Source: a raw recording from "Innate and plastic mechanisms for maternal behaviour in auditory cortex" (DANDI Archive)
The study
Mouse pups away from the nest emit ultrasonic distress calls, and virgin females can learn to retrieve them while co-housed with a mother and litter. The authors imaged calcium in excitatory or inhibitory neurons of the auditory cortex of female mice while playing pure tones, recorded pup calls, and calls morphed in tempo.

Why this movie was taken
It is one of many recordings, collected to compare cortical responses across sounds, cell types and pup experience; it was not picked for what it shows. Mouse EV17 (C57BL/6) is a pup-experienced, co-housed virgin; left auditory cortex in vivo, two-photon imaging of a calcium indicator (not named in the file) in excitatory neurons. A cell brightens as calcium rises with firing. Tempo-morphed pup calls were played; the session name includes '71b', listed as a prototype call, but sound times are not stored, so no change can be tied to a sound. One grey panel, scale not recorded, possibly rotated or mirrored. The clip covers raw frames 256-489 of 1220, 3.9 frames per s, 0 to 59.14 s of clip time; running mean of 3 frames (0.8 s), slight smoothing, fixed contrast, gamma 0.7. Motion and bleaching are not corrected, and brief events are blurred.

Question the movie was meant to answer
Do excitatory neurons in an experienced female change brightness while calls of different tempo are played, and which ones?

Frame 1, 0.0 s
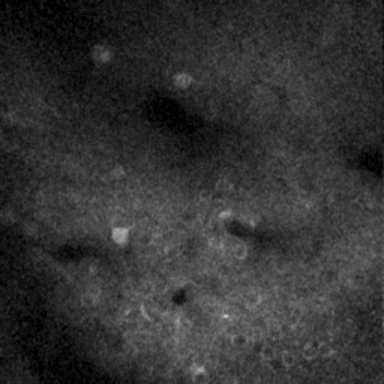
Excitatory neurons of the auditory cortex, probably pyramidal cells of the upper layers, receive sound-driven input from thalamus and neighbouring cortex. When one spikes, voltage-gated channels admit calcium, which binds the indicator; brightness jumps within a fraction of a second, then fades over about a second or more as pumps clear the calcium. Cortical firing is usually sparse, so few cells should light up at once. The experiment asks which neurons in this pup-experienced female respond as call tempo changes, a feature that may help a listener recognise a pup.

Most of the population appears to be at low calcium now. Several cells toward one edge show as faint rings, as expected when indicator fills the cytoplasm but not the nucleus, and the diffuse glow between them is neuropil, the mesh of labelled dendrites and axons. One angular soma with a thin process, probably a dendrite, is bright and filled through its centre. It may be firing, but a single frame cannot separate that from high indicator content or an unhealthy cell with indicator in its nucleus. The dark elongated and round gaps are probably blood vessels, which carry no indicator and shadow the tissue beneath.

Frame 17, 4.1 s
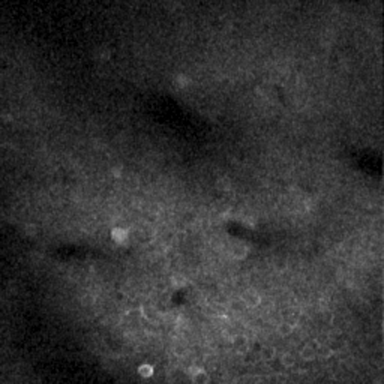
One excitatory neuron near the edge of the field fires in two separate episodes, probably short bursts of spikes. Its soma is invisible at 0.0 s, brightens by 0.8 s, peaks near 1.3 s, nearly vanishes by 3.3 s, and is bright again at 4.1 s. Rapid rise and slower loss fit calcium entering during spikes and then being cleared. Its dark nucleus suggests a healthy cell, and its neighbour does not flash with it, so a focus shift is an unlikely cause. The roughly 3 s spacing could reflect repeated sounds or spontaneous firing.

Two somata beyond the large vessel fade through the interval, as does the one at the tip of a smaller vessel. They may be clearing calcium from earlier firing, but slight changes in cell and vessel outlines mean tissue drift could contribute. The angular soma stays bright and dims only slightly, which now favours high indicator content or sustained calcium over a brief burst.

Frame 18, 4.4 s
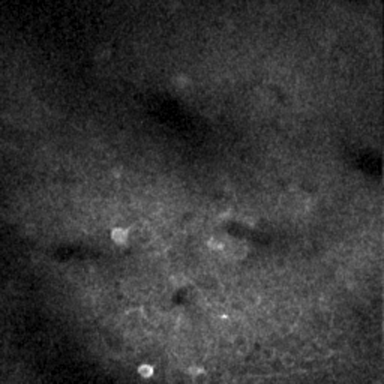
Several excitatory neurons probably begin firing together. Within about 0.3 s a patchy cell body, or two touching ones, lights up beside the small vessel where almost nothing showed before, the edge neuron brightens further, the angular soma turns upward and its process stands out, and a tiny spot, possibly a piece of dendrite or axon, strengthens. The neuropil between them also brightens, by nearly a tenth. Shared input from a sound could recruit cells this way, and so could a spontaneous burst of network activity or a change in arousal.

The cortex probably starts to move slightly along the depth axis as well, because the dark profile of the small vessel becomes less dark, more than the neuropil glow alone should cause. The round vessel gap and the ring-shaped neurons nearer the edge keep their outlines, so any shift is small and cannot easily explain all these cells brightening at once. The patchy cell is the most ambiguous, since it lies beside the vessel that changes; a decay with the vessels steady would favour firing.

The edge neuron's rise began about half a second before the vessel changed, which supports calcium entry there.

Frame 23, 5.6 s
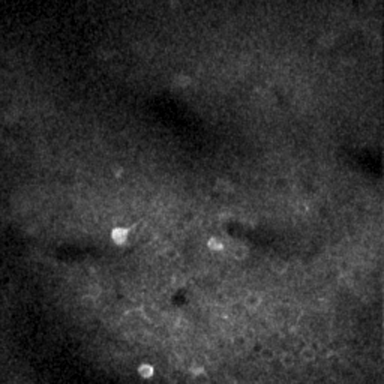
The angular neuron probably fires a strong burst, as part of a brief rise in activity shared with its neighbours. Its soma saturates the display from about 4.6 to 5.4 s and its process brightens, while the patchy cell beside the small vessel climbs to 4.9 s and the edge neuron reaches its peak. The neuropil glow peaks near 4.6 s, about 16% above its earlier level, and is back by 5.4 s, as expected if many dendrites and axons carry calcium briefly together; some of it may be light from outside the plane. Thin neurites appear only around 4.6 to 4.9 s, either filled with calcium or swept through focus.

The tissue also moves: the near end of the small vessel fills in at about 4.9 to 5.4 s and is dark again by 5.6 s, probably as the plane shifts and comes most of the way back. Both the angular soma and the patchy cell are still far above their earlier brightness after that return, which favours real firing in both, with calcium now being cleared. This weakens my reading of the angular soma as steadily bright.

The edge neuron dims slightly, probably clearing calcium, and the tiny bright spot largely fades.

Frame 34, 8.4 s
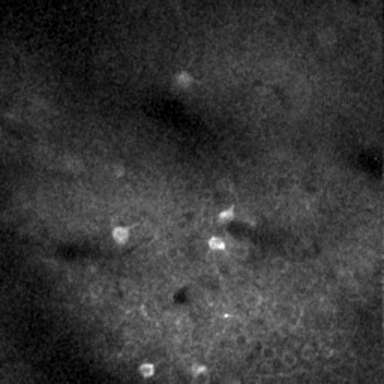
The edge neuron clears its calcium, then probably fires a third time. Its soma fades into the neuropil between 5.6 and about 7.2 s while nearby ring-shaped cells keep their outlines, as expected when pumps remove calcium after spiking stops. It is bright again at 8.4 s, some 4 s after its last episode, so firing recurs but is not clearly locked to one interval.

The neuron at the tip of the small vessel climbs from about 7.2 to 8.4 s, and its process, probably a dendrite, becomes visible. This gradual rise begins while the vessels look steady, favouring calcium building up over repeated spikes. The soma beyond the large vessel also brightens, mainly by 7.4 s. The patchy cell rises, dips at 7.9 s and rebounds, perhaps firing again.

At 8.4 s the round vessel gap turns angular and the tiny bright spot returns, so another depth shift probably inflates the latest increases. The angular soma dims throughout, weakening my idea of sustained calcium.

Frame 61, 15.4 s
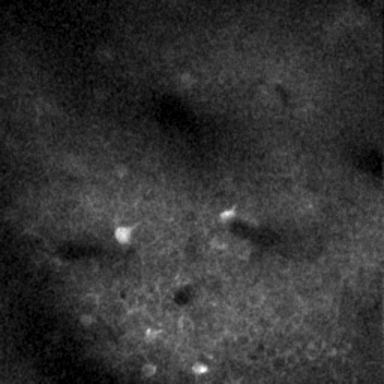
The angular neuron probably fires another strong burst. It dims, with a small bump near 10.5 s, to a low at about 11.5 s, then within half a second brightens through its soma and process until it saturates the display from 12.0 to about 14.1 s. It then falls gradually, as expected when calcium enters quickly during spikes and is cleared more slowly. This revises my view of it as mainly indicator-rich or unhealthy: it responds and clears calcium repeatedly, despite its filled centre.

The burst again comes with a shared event. The neuropil glow rises about 12% by 12.3 s, and the patchy cell rebounds with it. The near end of the small vessel also fills in from about 12 to 14 s, as it did near 5 s, so tissue movement and network activity recur together. The angular soma's jump is far larger than its neighbours' changes, so the movement alone is an unlikely cause.

The ring-shaped edge neuron stays bright from 8.4 to about 13.5 s and then fades while other ring-shaped cells keep their contrast, which favours calcium clearance; the patchy cell fades too, probably for the same reason. The tiny spot flashes by itself near 11 s with the vessels steady, which suggests calcium in a neurite.

At 15.4 s the edge neuron's neighbour is brighter and an irregular cell or neurite has appeared nearby; firing and refocusing both remain possible.

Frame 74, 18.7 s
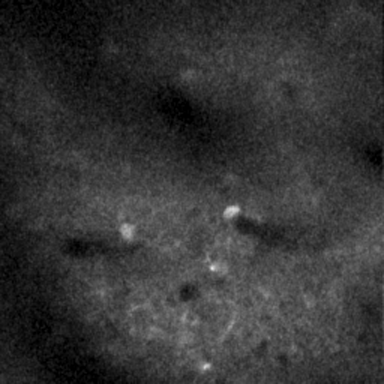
The cortex is probably sliding steadily through the imaging plane, so much of this interval shows new slices of cells rather than new firing. The soma at the small vessel's tip changes from a spiky shape with a process to a smooth oval, which calcium cannot do. The angular neuron loses its dendrite by about 16.9 s and keeps dimming, so calcium clearance after its burst and loss of focus are now mixed. The ring-shaped edge neuron disappears, and a branched neurite shows only around 16.4 to 16.9 s, as if the plane swept past it.

The irregular structure near the edge rounds into a soma, then fades by 17.7 s. The patchy cell returns at 17.7 to 18.2 s with ring-like outlines, then fades; that weakens my claim that its earlier fade favoured calcium clearance.

By 18.7 s a bright spot with a fine process and a fainter, soma-like body has appeared above the round vessel gap, from a mere point 0.5 s before. Firing is possible, but refocusing explains it as well.

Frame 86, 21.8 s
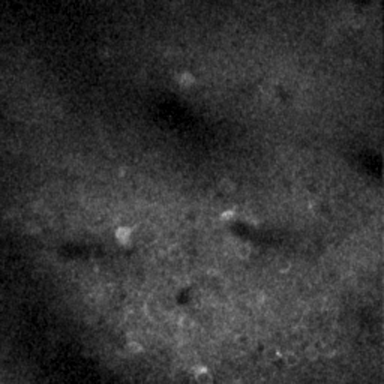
The imaging plane is probably returning to its earlier depth, so the cortex again shows the cell slices seen near the start. The angular neuron regains its dendrite-like process by about 20.2 s and small ring-shaped somata re-emerge near the edge from about the same time, while the curved neurites vanish by 19.7 to 20.2 s. The soma at the small vessel's tip narrows from an oval to a ragged strip, which fits a new cut through the cell better than calcium loss alone.

The bright spot with its process and soma-like body softens, then largely disappears between 20.2 and 21.2 s. Calcium clearance could do this, but the timing favours a cell or neurite leaving focus.

The soma beyond the large vessel is the best candidate for firing: it is faint until 20.2 s, brightens by 20.7 s, then dims slightly, as expected for rapid calcium entry and slower removal. Refocusing remains possible, because the ring-shaped cells are sharpening around then.

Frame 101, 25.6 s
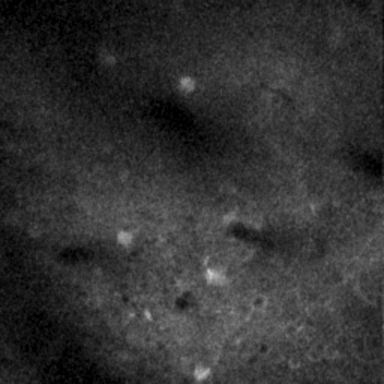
The neuron beyond the large vessel probably fires a burst, strengthening its case as an active cell. It brightens by 22.5 s and peaks near 23.0 s, when two thin processes, probably dendrites, stand out, then fades over about 2 s. Vessel gaps and ring-shaped cells change little during the rise, so calcium entry explains it better than refocusing; the later loss of its processes may be partly drift.

From about 23.6 s the cortex probably slides through the imaging plane again. Ring-shaped somata fade, the angular neuron loses its dendrite, the soma at the small vessel's tip dwindles, and edge neurites appear briefly. The spot above the round vessel gap returns from point to soma as it did near 18.7 s, now with branched dendrites at 25.1 s. That repeat suggests one neuron entering focus at a particular depth. Its dimming by 25.6 s could be calcium clearance, but neurites elsewhere vanish too, so its firing remains unproven.

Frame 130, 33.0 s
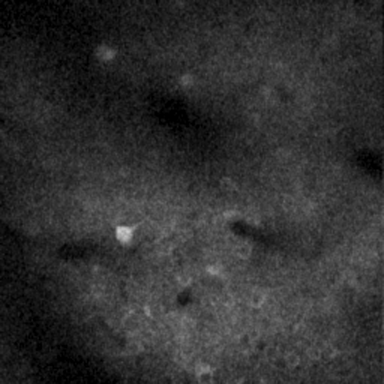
The cortex probably moves back toward the depth imaged earlier, so the neurons are again cut through different parts. The cell above the round vessel gap loses its branched dendrite by 26.9 s and dims to a faint patch near 28.5 s. It then roughly doubles in brightness by 29.7 s, when a short process reappears, and fades again to about 32 s. A new burst followed by calcium clearance would give this rise and slow fall. The tissue jolts around 29.5 to 30.3 s, however, so a brief return of the cell into focus remains possible. A bright soma at the edge also fades by 26.9 s, as nearby ring-shaped cells sharpen.

The angular neuron brightens in separate steps rather than one slow climb. It rises modestly from its lowest level at about 26.5 s to 28.4 s, sinks until 30 s, then climbs sharply to a peak near 31.2 s, falls back by 32.3 s and partly recovers by 33.0 s, with its dendrite clear again from 31.7 s. The 31 s peak, with a rise of about a second and a slower fall, suggests moderate spiking, below the level that saturates the display. Refocusing may add to it.

Beyond the large vessel, one soma dims over several seconds while its neighbour slowly brightens. The dimming continues the clearance after its burst near 23 s; the slow rise suits drift through the plane better than a brief burst.

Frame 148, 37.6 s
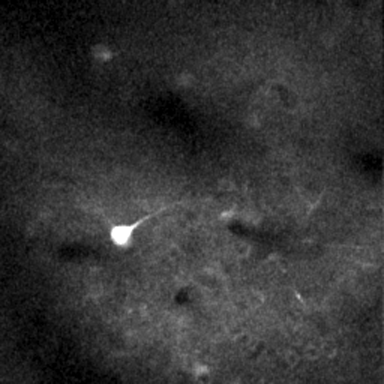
The angular neuron probably fires its most prolonged burst so far. Its soma dims from 33.0 to 34.6 s, stays low and recovers only slightly by 36.9 s, then within about half a second brightens until it saturates the display. Its earlier bursts near 5 and 12 s saturated too, so their peaks cannot be compared. Its main process also lights up over several soma lengths, farther than before, and a faint second one appears on the opposite side. Calcium probably rises in the dendrites too, since spikes can travel back into them and open calcium channels there; the bright indicator would also reveal thin branches that were too faint before.

The plane shifts as well: ring-shaped somata near the edge blur by 37.6 s, and a short neurite visible at 36.1 s vanishes, then returns. No other soma surges comparably, so refocusing alone is unlikely.

The cell above the round vessel gap shows a bright point and faint soma at 36.1 s, then fades by 36.9 s. A brief depth shift fits, because the neurite comes and goes with it, but firing remains possible.

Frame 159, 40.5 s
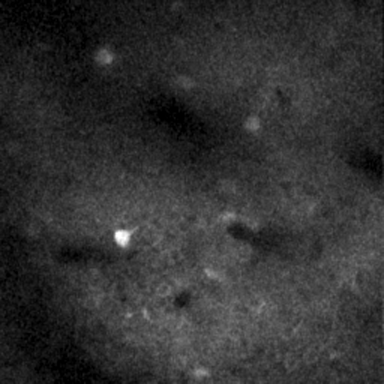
A second neuron, beside the round vessel gap, probably fires a brief burst while the angular neuron clears calcium from its own. The second cell is absent at 38.1 s, appears by 38.7 s with short processes, peaks near 38.9 s, then fades to a thin ring by 40.5 s. Its dark nucleus suggests a healthy cell, and its outline survives while the vessel gap barely changes, so the fading fits calcium removal. Its onset is less secure: the bright neurite near the edge fades between 38.1 and 38.7 s, so the plane shifted too.

The angular soma stays saturated to about 38.7 s, then dims over the next 2 s, as expected for slow clearance after strong firing. Its long dendrite is lost by 38.9 s but a stub returns by 39.9 s, so refocusing contributes there.

Beyond the large vessel, a round soma emerges by 39.4 s and persists; it lacks a decay, so drift into focus is as likely as firing.

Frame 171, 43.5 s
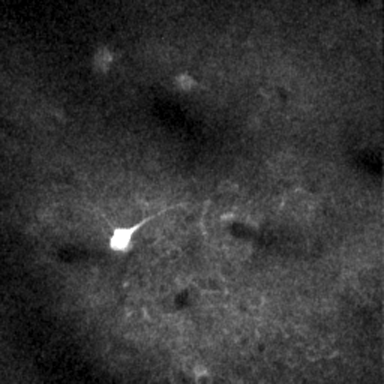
The angular neuron probably fires another strong burst before fully clearing the calcium from its last. Its soma dims steadily to 42.0 s, turns sharply upward by 42.5 s and saturates the display by 43.0 s, with processes emerging on both sides. The vessel gaps barely change during this rise and no other soma surges with it, which favours calcium entry during spiking. The onset comes about 5 s after the previous one; repeated sounds or intrinsic firing could both produce that.

By 43.5 s the plane has probably shifted too. The angular soma changes outline, and fine neurites appear near the small vessel and round vessel gap, so refocusing helps reveal its long, curved dendrite. The brightening soma beside the large vessel is equally ambiguous.

A round soma beyond the large vessel, probably the one I called persistent, fades by 42.0 s, as does an elongated cell near the round gap. Calcium clearance fits, but ring-shaped cells sharpen at the edge meanwhile, so drift remains possible.

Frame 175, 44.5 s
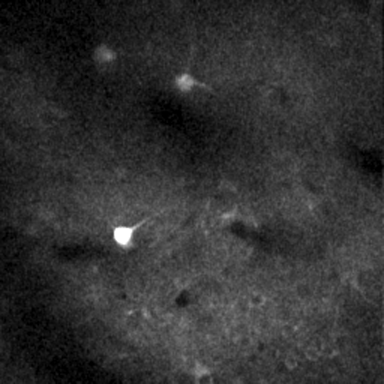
The angular neuron still holds high calcium, but the cortex is probably sliding back through the imaging plane, so its visible dendrite is cut short. The soma stays saturated throughout, hiding any early clearance. Its long curved dendrite shortens steadily to a straight stub by 44.5 s, and the faint opposite process is nearly lost by 44.0 s. Thin dendrites can clear calcium faster than a soma, but the soma outline also becomes more compact, neurites by the round vessel gap vanish by 44.0 s, and ring-shaped cells become clearer near the edge, so refocusing probably contributes much of this. A separate curved neurite peaks near 43.8 to 44.0 s and fades, as if the plane swept past it.

The soma beside the large vessel brightens by 43.8 to 44.0 s and shows a short process and a faint second one. This resembles the two-process burst near 23 s, probably in the same neuron, so firing is plausible. It has not yet decayed, so refocusing remains possible.

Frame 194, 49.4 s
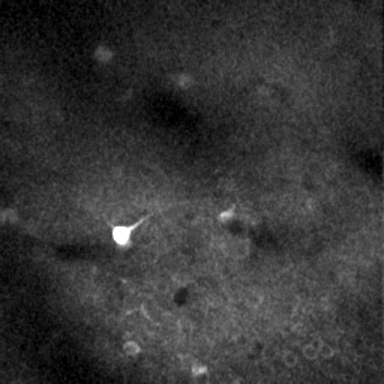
The neuron beside the large vessel probably clears calcium after firing. Its soma fades steadily from 44.5 to about 47.1 s and its processes disappear, while the vessel gaps change little. This supplies the decay missing earlier and strengthens the case for a burst. It lies exactly where the cell beyond the large vessel fired near 23 s, with the same two processes, so one neuron has probably burst twice, about 21 s apart.

The angular neuron remains saturated, but its dendrite shortens to a stub by 47.1 s, then lengthens again by 48.6 s as the opposite process returns. The small vessel's profile stays steady to about 48.9 s, so clearance followed by renewed spiking fits somewhat better than the plane moving away and back; saturation hides the soma's calcium course.

Beside the round vessel gap, a ring-shaped soma stands out at 47.1 to 47.4 s and is nearly gone by 47.9 s. It is in the same place as the cell that fired near 39 s, so the same neuron has probably responded again, more weakly.

The soma at the small vessel's tip brightens by about 47.6 s and regains its process, and a ring-shaped neuron near the edge, not the one that fired early in the recording, brightens from about 48.6 to 49.4 s. Its dark nucleus suggests a healthy cell. From about 49.2 s the near end of the small vessel begins to fill in, so the plane is moving by the end and firing and refocusing are harder to separate.

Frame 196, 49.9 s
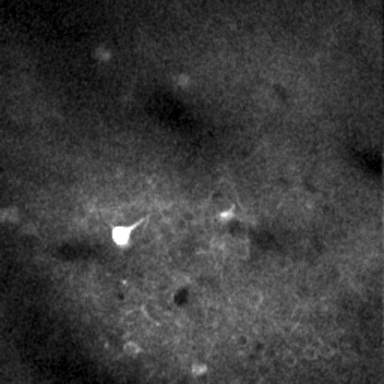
Activity probably rises across the local network at once, as it seemed to near 4.6 and 12 s. In this half second the neuropil glow increases by about a tenth over the whole field, fine curved neurites emerge around the small vessel, the soma at its tip brightens, the patchy cell beside it rises weakly, and another soma begins to show beside the angular neuron. Shared input to many dendrites and axons would do this, whether driven by sound, arousal or the cortex's own activity.

The tissue moves at the same moment. The near end of the small vessel loses much of its darkness, as it did in the two earlier events, while other small dark gaps, probably capillaries in cross-section, stand out more. Depth movement therefore brings some neurites into view and may add to the glow. The dark vessels brighten too, so part of the glow is probably light from outside the plane.

The angular neuron's soma stays saturated, while its main dendrite loses its faint far end and the opposite process shortens. Loss of focus or calcium clearance could explain this.

The ring-shaped edge neuron that had just brightened dims slightly to a broken ring. Its neighbours keep their contrast, but its outline changes, so this is not the clean decay that would establish firing.

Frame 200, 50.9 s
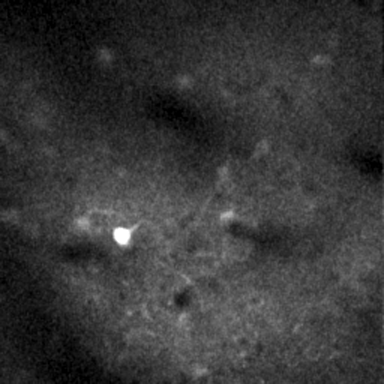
Several neurons come up together as the shared event peaks. By 50.2 to 50.4 s somata brighten beside the angular neuron, with an arched neurite above one, beyond the small vessel's tip and farther off, and the tip soma and patchy cell reach their own maxima near 49.9 to 50.2 s. The neuropil glow peaks at the same time and then sinks to about half of its rise by 50.9 s. A sound or a spontaneous network burst could recruit cells like this, and the soma beside the angular neuron keeps brightening for about half a second, as calcium building up would.

The plane also moves, so recruitment and refocusing are mixed. The near end of the small vessel darkens again, a ring-shaped edge cell and the curved neurite near the round vessel gap fade, and a small capillary-like gap is lost. Calcium alone would not reshape vessels. The new somata could therefore partly be cells entering focus, and only a decay with the vessels steady would settle it.

The angular neuron's soma remains saturated and becomes rounder, while its dendrite shortens and the opposite process vanishes. The soma at the small vessel's tip dims from its peak and loses its process. Calcium clearance could contribute to both, but refocusing explains their altered shapes better.

A bright point near the round vessel gap, seen at 49.9 s, fades without opening into a soma.

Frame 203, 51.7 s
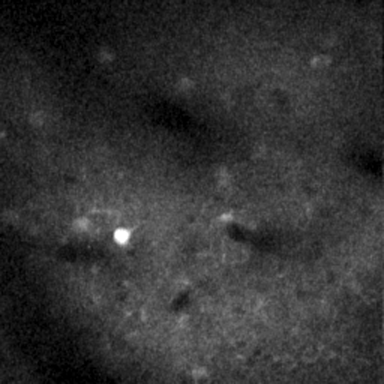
The shared rise in activity subsides, and no neuron shows a clear new burst. The neuropil glow falls back to its level before the event by 51.7 s, as expected when calcium is cleared from many fine dendrites and axons.

The cortex probably keeps moving through the imaging plane. The round vessel gap stretches into a slanted oval from 51.2 s, as expected if the plane now cuts a tilted stretch of that vessel, and the small vessel's near end darkens and sharpens. Short straight neurites beside the small vessel stand out around 51.2 to 51.5 s and then weaken, while the one next to the round gap blurs and fades, so different dendrites or axons are passing through focus.

The angular neuron's saturated soma becomes slightly smaller and rounder, and its dendrite fades to a faint stub. Calcium clearance could contribute, but a slice farther from the dendrite's base would do the same.

The soma beside the angular neuron and its arched neurite persist without a marked decay while the glow around them is gone. The soma may be holding calcium from spikes or may simply have stayed in focus; these frames do not separate the two. Farther off, one faint soma fades into the neuropil.

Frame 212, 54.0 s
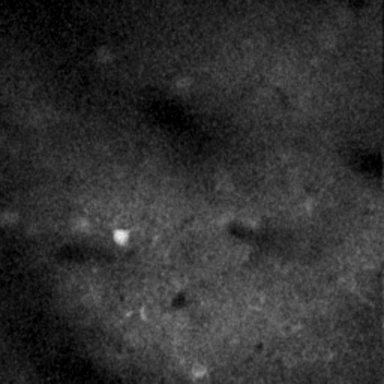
The angular neuron is probably clearing calcium at last, after staying saturated since about 43 s. The brightest part of its soma still saturates to about 53.0 s, then the cell dims steadily to 54.0 s while regaining its angular outline and changing little in size. That gradual fall fits calcium pumps working after spiking slows or stops. Its dendrite persists as a stub to about 53.3 s and then nearly disappears.

At the edge, the neighbour of the neuron that fired early in the recording roughly doubles in brightness from 52.0 to 53.0 s, then loses much of that by 54.0 s. A rise within a second and a slower fall suit a burst, but the plane is moving, so this is only a candidate.

Depth movement continues. The round vessel gap becomes compact again by 52.2 s, and ring-shaped somata near the edge sharpen at 52.2 to 52.5 s before blurring. Two short neurites and a capillary-like gap beside them appear together at 52.2 s, weaken, and return by 53.8 s, as if the plane moved away and back.

The soma at the small vessel's tip holds until 53.3 s and then fades quickly, while the soma beside the angular neuron dims gradually and its arched neurite is lost by 52.7 s. Either calcium removal or loss of focus could explain these changes.

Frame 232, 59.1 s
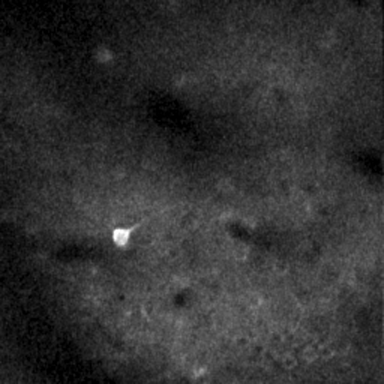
The angular neuron probably resumes firing, with two rises in calcium. Its soma keeps dimming to about 54.5 s, which supports clearance, then brightens within about a second to saturate again near 55.3 to 55.8 s as its dendrite reappears. It fades unevenly until 58.4 s, then within 0.8 s brightens to near saturation with a clear dendrite. Fast rises and a slower fall fit calcium entering during spikes and then being pumped out. The round vessel gap changes little during the last rise and no other soma surges with it, though a nearby capillary-like gap and ring-shaped edge cells sharpen, so refocusing may help reveal the dendrite.

During the first rise the ring-shaped neuron beside the round vessel gap, which lit up near 39 and 47 s, shows again faintly around 55.1 to 55.6 s. It may be firing again, but the tissue shifts then and other rings and neurites also appear.

The soma beside the angular neuron is gone by 55.8 s. A patch beyond the large vessel is bright only around 54.8 s, and could be a brief response or a passing slice. A round soma farther off brightens until about 57 s and persists, which suits drift as well as firing.

The angular neuron is thus the clearest repeatedly active cell, but without sound times its bursts cannot be assigned to call tempo.

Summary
Excitatory neurons of the auditory cortex combine sound-driven and local input. When they spike, calcium enters through voltage-gated channels, brightens the indicator, and is then pumped out over seconds. Activity here was sparse: most somata stayed faint while a few cells rose. A ring-shaped edge neuron probably fired near 1.5 and 4.6 s and again from 8.4 to about 13.5 s. One neuron beside the large vessel probably fired twice, near 23 and 44 s, each time showing the same two processes. A ring-shaped neuron beside the round vessel gap fired near 39 s and lit up more weakly near 47 s.

The angular neuron was the clearest active cell. It surged near 4.6, 12, 37 and 42.5 s, saturating the display each time, with a smaller peak near 31 s. After the 42.5 s rise it stayed saturated to about 53 s, dimmed, then rose again near 55.5 and 59 s. Its dendrite often brightened with the soma.

Some changes were shared. Near 4.6, 12 and 50 s the neuropil glow rose by roughly 12 to 16% within about a second. The edge, patchy and angular cells brightened near 4.6 s, the patchy and angular cells near 12 s, and several faint somata appeared near 50 s. The tissue moved in the same seconds, filling in the near end of the small vessel. Longer movements through the plane came at 15 to 20, 23 to 26 and 50 to 56 s, with a jolt near 30 s.

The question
The movie answers this partly. Some excitatory neurons do change brightness during the recording, and the angular neuron is the most convincing: compare 0.0 s with 4.9, 13.3, 37.6 and 59.1 s. At about 37 s it surged with no comparable change in other somata, and after 5.6 s it still held calcium once the small vessel was dark again. The neuron beside the large vessel is the next best case, because it brightened and decayed twice. The edge neuron is also good early on, since it rose and fell while other ring-shaped cells kept their contrast. The patchy cell, the soma at the small vessel's tip and the cells appearing near 50 s remain mixed with depth movement. Whether any change was evoked by a call, or depended on tempo, is not answered, because sound times are absent. One animal also cannot show an effect of pup experience.

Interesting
1. The angular neuron stayed bright for about 10 s after 42.5 s, far longer than after its earlier surges; saturation prevents comparing their peaks. This could mean sustained or repeated firing, but its filled centre could also mark indicator in the nucleus. Cortical neurons with nucleus-filled indicator show abnormal calcium activity in other work [PMC9699699]. The activity is fairly certain, its cause is not. Sound-aligned trials, a nuclear marker and targeted recording of spikes would test this.

2. The angular neuron's dendrite lit up over several soma lengths near 37.6 and 43.5 s. Spikes travelling back into the dendrite could load it with calcium, or refocusing and a brighter indicator could simply reveal it. I am moderately unsure. Fast volumetric imaging with a calcium-insensitive structural dye would separate these.

3. Rises of the neuropil glow and small tissue movements came together, near 4.6, 12 and 50 s. In other mice, brief whisking with a whole-body twitch occurs spontaneously or after sounds, and some auditory cortical neurons follow it [PMC13326863]. These events could therefore be sound responses, movement or arousal signals, or partly depth artefact. The coincidence is clear, its cause is a guess. Body video, pupil tracking, sound times and depth correction would test which comes first.

